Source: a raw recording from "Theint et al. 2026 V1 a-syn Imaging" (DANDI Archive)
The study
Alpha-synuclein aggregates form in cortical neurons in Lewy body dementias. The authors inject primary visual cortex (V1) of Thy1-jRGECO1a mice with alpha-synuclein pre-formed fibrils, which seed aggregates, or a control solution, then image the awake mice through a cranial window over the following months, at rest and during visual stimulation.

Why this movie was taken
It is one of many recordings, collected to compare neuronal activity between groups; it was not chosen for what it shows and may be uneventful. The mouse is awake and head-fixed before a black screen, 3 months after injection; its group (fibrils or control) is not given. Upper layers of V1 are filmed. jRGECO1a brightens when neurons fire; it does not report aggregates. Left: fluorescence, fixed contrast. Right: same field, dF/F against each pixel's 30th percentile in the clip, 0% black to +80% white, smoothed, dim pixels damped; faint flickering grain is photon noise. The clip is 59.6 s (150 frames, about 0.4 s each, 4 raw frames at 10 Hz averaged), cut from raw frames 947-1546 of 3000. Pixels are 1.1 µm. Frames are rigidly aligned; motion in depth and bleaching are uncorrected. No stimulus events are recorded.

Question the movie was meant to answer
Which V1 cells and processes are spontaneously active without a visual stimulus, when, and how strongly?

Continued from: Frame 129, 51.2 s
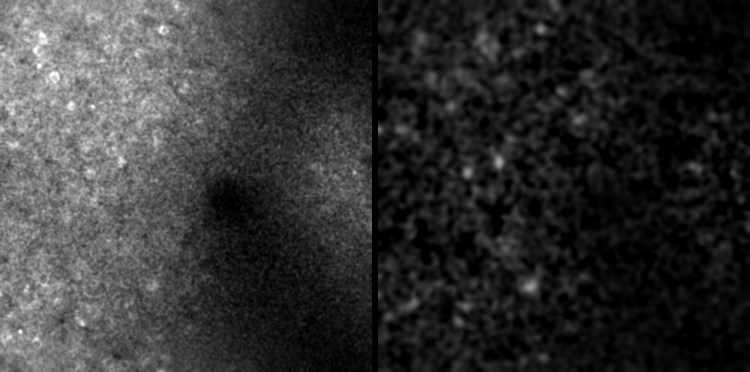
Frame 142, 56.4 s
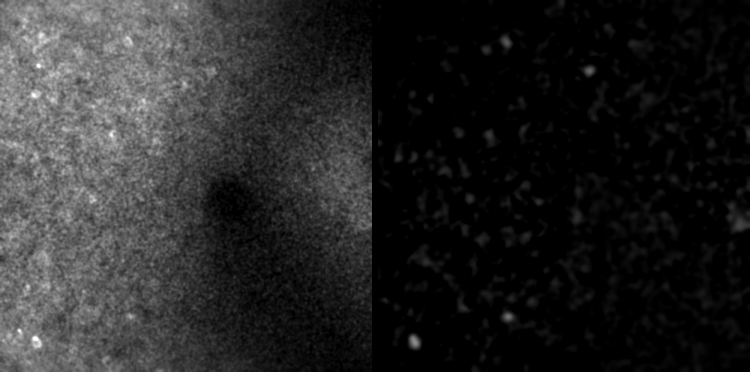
Firing becomes sparse again after a last shared rise, and one neuron fires repeatedly. One of the left mid-field pair recovers from 51.6 s and stays strong through 52.4 s, joined by a left-edge soma at 52.0 s, while its partner fades. At 52.4 s the neuropil rises broadly and an upper-left neuron reaches the ceiling. By 52.8 s the pair member has faded in place, as clearance predicts, and an upper-left neighbour joins the first, both at or near the ceiling, probably from bursts.

By 53.6 s that neuropil signal has collapsed and both upper-left cells are near baseline. The first one's ring stays visible as it fades over 53.2-53.6 s, so clearance is the likelier cause. A different soma above the pair is moderately raised, the cell that fired at 25.2 s. At 55.6 s the same pair member returns strongly in the same place, suggesting another bout, and a right-edge soma rises, then weakens.

At 56.4 s the left tissue falls to its baseline while the right stays faintly raised, much as at 49.6 s, from weaker input or a small depth shift. A lower-left corner neuron leads; its ring was already visible at 55.6 s with little dF/F, which favours recent spiking.

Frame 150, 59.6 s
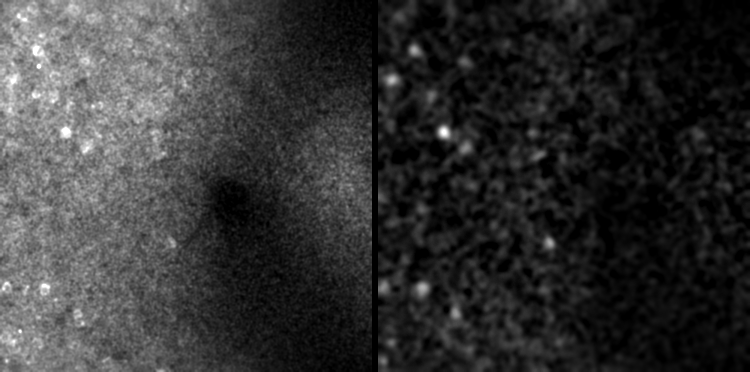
The network ends much as it has behaved throughout, with small, changing sets of neurons firing over a weak shared signal. As the diffuse signal returns at 56.8 s, an upper mid-field soma, already faintly raised, strengthens and then fades by 58.0 s, consistent with a short burst and calcium clearance. At 58.4 s the neuropil is modestly raised but few somata respond, so any common drive is probably mostly subthreshold. At 58.8 s an upper-left-of-centre neuron is strongly raised for a single frame.

An upper-left neuron is active at 57.6 s, fades by 58.4 s with its ring still visible, and rises again at 59.2 s, which favours two bouts over refocusing. By 59.2 s two neighbouring left-side signals, about 30 µm apart, approach the ceiling together. They are not the pair that peaked at 50.8 s. One stays strong at 59.6 s, probably from continued spiking; the other, irregular and perhaps a soma with a proximal dendrite, drops sharply and lies where a soma fired at 25.2 s. The soma below and left of the dark patch strengthens, while lower-left rings replace one another, so small depth shifts may still obscure some onsets.

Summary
Upper-layer V1 excitatory neurons fire here without a stimulus, in brief, sparse bouts set against a fluctuating neuropil signal. Calcium enters with spikes, jRGECO1a brightens, and strong somatic peaks typically fall to about 60% after 0.4 s and 30% after 0.8 s. Different small sets lead in turn, although several cells reach the ceiling together at 13.2 s. The broadest activations, 10-16% above the usual field level, come at 14.4, 28.0, 32.4, 50.4 and 52.4 s, with weaker ones at 10.8 and 26.4 s. They probably reflect recurrent, thalamic or arousal-related input, with some refocusing, clearest at 14.8 s. One upper mid-field neuron stays near or above +80% from 28.0 to 29.6 s while the neuropil wanes, so it probably spikes repeatedly. Several lower-left and mid-field neurons fire, pause and resume together at 32-35 s, and two neighbouring left mid-field neurons peak together at 50.8 s. Field-wide drops of 7-11% recur, as at 6.8, 23.6, 30.0, 36.8, 41.2 and 49.6 s, and fewer somata are active in them. Fixed bright points keep their brightness, so withdrawal of activity is more likely than a change in illumination or a large depth shift. No progressive change in activity is evident over the minute.

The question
Partly. The movie shows which visible somata are probably active, roughly when, and that the strongest reach or exceed +80% dF/F. The best evidence is cells that rise and fade in place with their rings still visible: the lower-left somata around 32.4 s, the left mid-field neurons at 50.4-52.8 s and an upper-left neuron at 18.0, 52.4 and 57.6-59.2 s. The sustained 28.0-29.6 s bout is also strong. Neuropil swings are modest but track the number of active somata, and elsewhere V1 neuropil fluctuates coherently over at least 200 µm (PMC5519560), so they are probably largely neural. Small depth changes cannot be excluded, and no individual dendrite or axon is securely active. Spike counts are unavailable, the most deeply shadowed tissue cannot be judged, and one mouse of unknown group says nothing about alpha-synuclein.

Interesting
1. Two left mid-field neurons about 35 µm apart reach the ceiling together at 50.8 s, were active together at 32.4 s, and are correlated over the minute (r about 0.5, above time-shifted controls). The neighbouring signals at 59.2 s are other cells. The pair may share input or excite each other. Confidence is moderate for the correlation and low for the cause. The full recording with distance-matched pairs, then paired stimulation, would test this.

2. One upper-left soma stands out alone in field-wide dips at 6.8, 23.6, 36.8 and 49.6 s, and is strong at 40.8 s just before another. It may fire when its neighbours withdraw, which its fading in place at 36.8-37.6 s supports, or a small depth shift may favour it. Any link to behaviour is a guess. Volumetric imaging with an inert second fluorophore, plus running and pupil recordings, could separate these.

3. Some compact profiles are bright with little dF/F. The smallest, which stay in place throughout, are probably jRGECO1a accumulated in lysosomes, which is known in this sensor and these lines (PMC4846379, PMC6181368); lipofuscin is an alternative. A larger left-side cell that brightens and dims may be a weakly active neuron or one near the edge of focus. Spectral imaging, stacks and later histology for LAMP-1, lipofuscin and phosphorylated alpha-synuclein would distinguish these.

